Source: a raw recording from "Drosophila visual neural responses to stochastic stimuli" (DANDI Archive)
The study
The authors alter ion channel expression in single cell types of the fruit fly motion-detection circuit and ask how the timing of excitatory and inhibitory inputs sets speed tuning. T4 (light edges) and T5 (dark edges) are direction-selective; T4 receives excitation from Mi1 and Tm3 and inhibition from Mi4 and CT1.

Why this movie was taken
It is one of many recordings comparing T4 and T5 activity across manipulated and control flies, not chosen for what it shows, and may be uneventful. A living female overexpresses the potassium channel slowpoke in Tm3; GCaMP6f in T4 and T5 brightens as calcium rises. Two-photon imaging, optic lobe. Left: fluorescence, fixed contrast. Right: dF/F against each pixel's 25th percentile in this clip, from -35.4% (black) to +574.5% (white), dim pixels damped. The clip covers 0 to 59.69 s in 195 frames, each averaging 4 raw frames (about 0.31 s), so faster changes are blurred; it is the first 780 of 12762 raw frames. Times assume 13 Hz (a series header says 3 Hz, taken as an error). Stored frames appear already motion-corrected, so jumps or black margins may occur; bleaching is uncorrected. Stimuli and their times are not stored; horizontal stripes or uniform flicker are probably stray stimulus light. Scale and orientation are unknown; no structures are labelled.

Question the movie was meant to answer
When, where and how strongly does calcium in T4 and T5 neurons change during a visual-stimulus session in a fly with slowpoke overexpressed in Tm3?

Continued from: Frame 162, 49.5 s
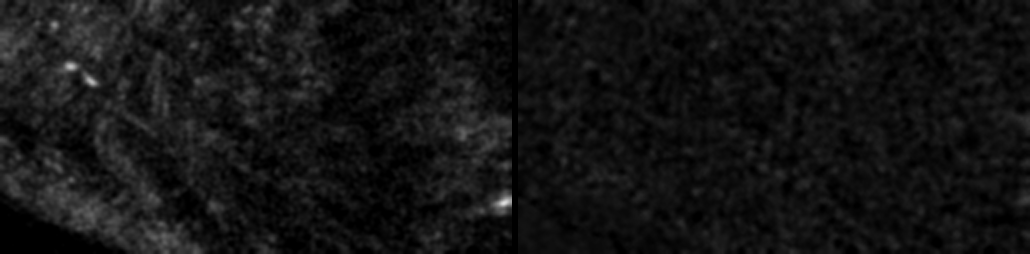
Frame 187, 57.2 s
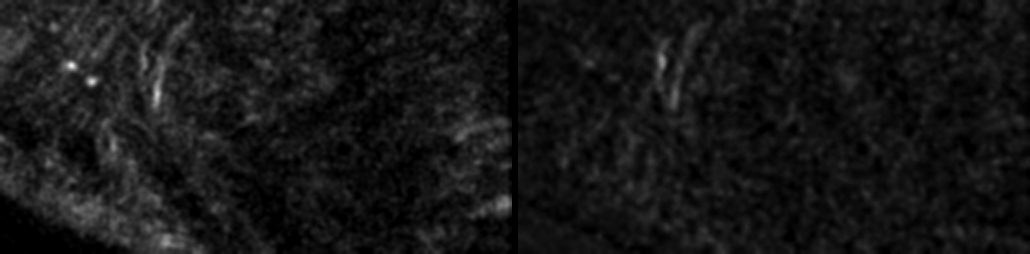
The T4/T5 population rests for most of this interval in steady darkness, then calcium rises in a few neurites between 56.0 and 57.2 s, just as the background light begins to climb. Two parallel processes on the central side of the upper spots reach moderate dF/F, while the central arbor stays silent and the edge neuropil rises only slightly. Fine processes were already faintly visible there at rest, and both upper spots hold their places, so this is probably depolarisation opening calcium channels rather than tissue sliding sideways. An arc in the opposite neuropil becomes visible with little dF/F as a nearby bright spot fades, so a small depth shift may add to the signal.

Neurites in this area also led the first and third bouts, the two that began with rising light, so a fifth, again probably led by T4 cells, may be starting. The regular alternation of light and dark favours repeated stimulation over spontaneous activity. A weak rise in several thin processes at 52.0 s, gone by 53.5 s, was too slight to count as a bout and came with no change in light.

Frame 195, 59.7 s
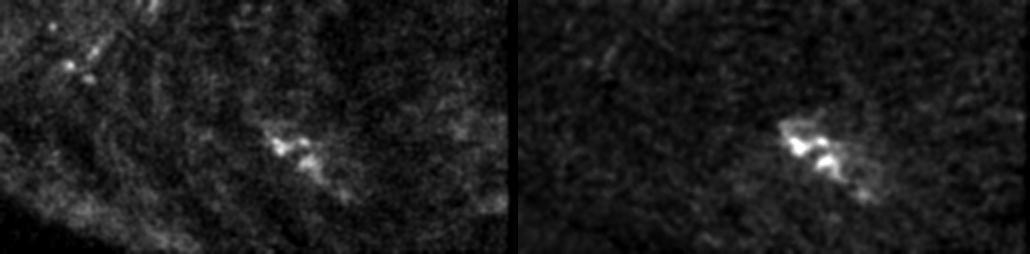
A fifth bout of calcium activity takes hold while the background light rises, confirming the start suggested at 57.2 s, and T4 is again the likelier source. The two leading neurites give way by 58.2 s to several longer, curved ones at modest dF/F, while swellings near the opposite neuropil, at the field's border, rise until about 58.8 s as the neurites fade. Activity then moves inward: the central arbor, silent at 58.8 s, reaches near saturation by 59.4 s.

By 59.7 s its peak moves toward the upper spots, the brightest swelling falling to a dim remnant while neighbours saturate. These are the same swellings, in the same order, as at 11.4 and 11.7 s, exactly 48 s earlier. So faithful a repeat fits one light edge shown again in the same direction, exciting the same T4 terminals as it passes. It is hard to explain by chance shifts in depth, and the main upper spot holds its place.

The return to the first row of swellings also shows that the third and fourth bouts used different cells rather than a drifted plane. The edge neuropil is quiet, but in the first bout it had not yet flared at this stage either. The clip ends before decay, and without a control slowpoke's effect cannot be judged.

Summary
T4 and T5 neurons compare inputs from neighbouring points in space. When excitation outweighs inhibition they depolarise, calcium enters, and GCaMP6f brightens. Extra slowpoke in Tm3 probably weakens or shortens one excitatory input to T4.

The population rested until about 9.5 s, then produced five bouts: 9.5-15.1 s, 22.5-25.8 s, 32.3-39.4 s, 44.9-48.3 s, and one from about 56 s that was still under way at 59.7 s. In each, activity passed along a row of central swellings in order. Bouts one and two ran inward along one row and out at the far border; three and four ran the opposite way along an adjacent row; five repeated the start of one, with the same swellings 48 s later. This is what T4/T5 terminals in neighbouring lobula plate layers would do, since adjacent layers represent opposite directions of motion (PMC7069908). The background, probably stray stimulus light, rose with bouts one, three and five and fell with two and four, so light edges probably drove T4 and dark edges T5. In steady light or darkness the neurons were silent. Most one-frame losses fit GCaMP6f decay; slow focus drift occurs over the minute but does not explain the ordered sweeps.

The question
The movie answers when and where well. Sweeps sharing a direction pass the same swellings 12 s apart, light then dark. The strongest signals lie in central swellings, which reach or exceed the top of the scale, about 575% dF/F, in bouts one, three, four and five, and about 520% in bout two. Edge neuropil responds only as light rises (strongly at 12.6 s, modestly at 33.8 s). Neuropil beyond the upper spot responds as light falls (24.3 and 46.2 s), and a swelling in the opposite neuropil reaches about 500% at 47.7 s. The frame at 0.0 s shows near rest, with a small response at 0.3 s.

T4 and T5 can be separated only by inference from stray light. Raw dF/F includes that light, roughly 25% across the field in the bright periods. Strong responses during rising light show that slowpoke in Tm3 has not silenced the light-edge pathway, but any change in size or timing needs matched controls and stimulus logs.

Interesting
1. Two adjacent rows carried sweeps in opposite directions, each once during rising and once during falling light. This would show T4 and T5 of one preferred direction sharing a lobula plate layer. Confidence is moderate to high for the opposite sweeps, moderate for the layers; stimulus logs and a neuropil label would test it.

2. Edge neuropil answered only rising light, and neuropil beyond the upper spot only falling light. They may contain T4 and T5 processes respectively. Its quiet at 59.7 s is not adaptation, because the clip stops before the phase at which it flared in the first bout. Confidence is moderate; separate T4 and T5 drivers would test it.

3. Signals during rising light were at least as widespread as those during falling light (about 10% and 5% of the field against 4% at the peak of the complete bouts), despite slowpoke in Tm3. Two control recordings also showed larger light responses. Mi1 supplies about 35% of T4 input synapses and Tm3 about 16% (PMC5435463), so Mi1 could sustain T4 drive. Confidence is low with one fly and differing fields; speed tuning across many flies would test it.

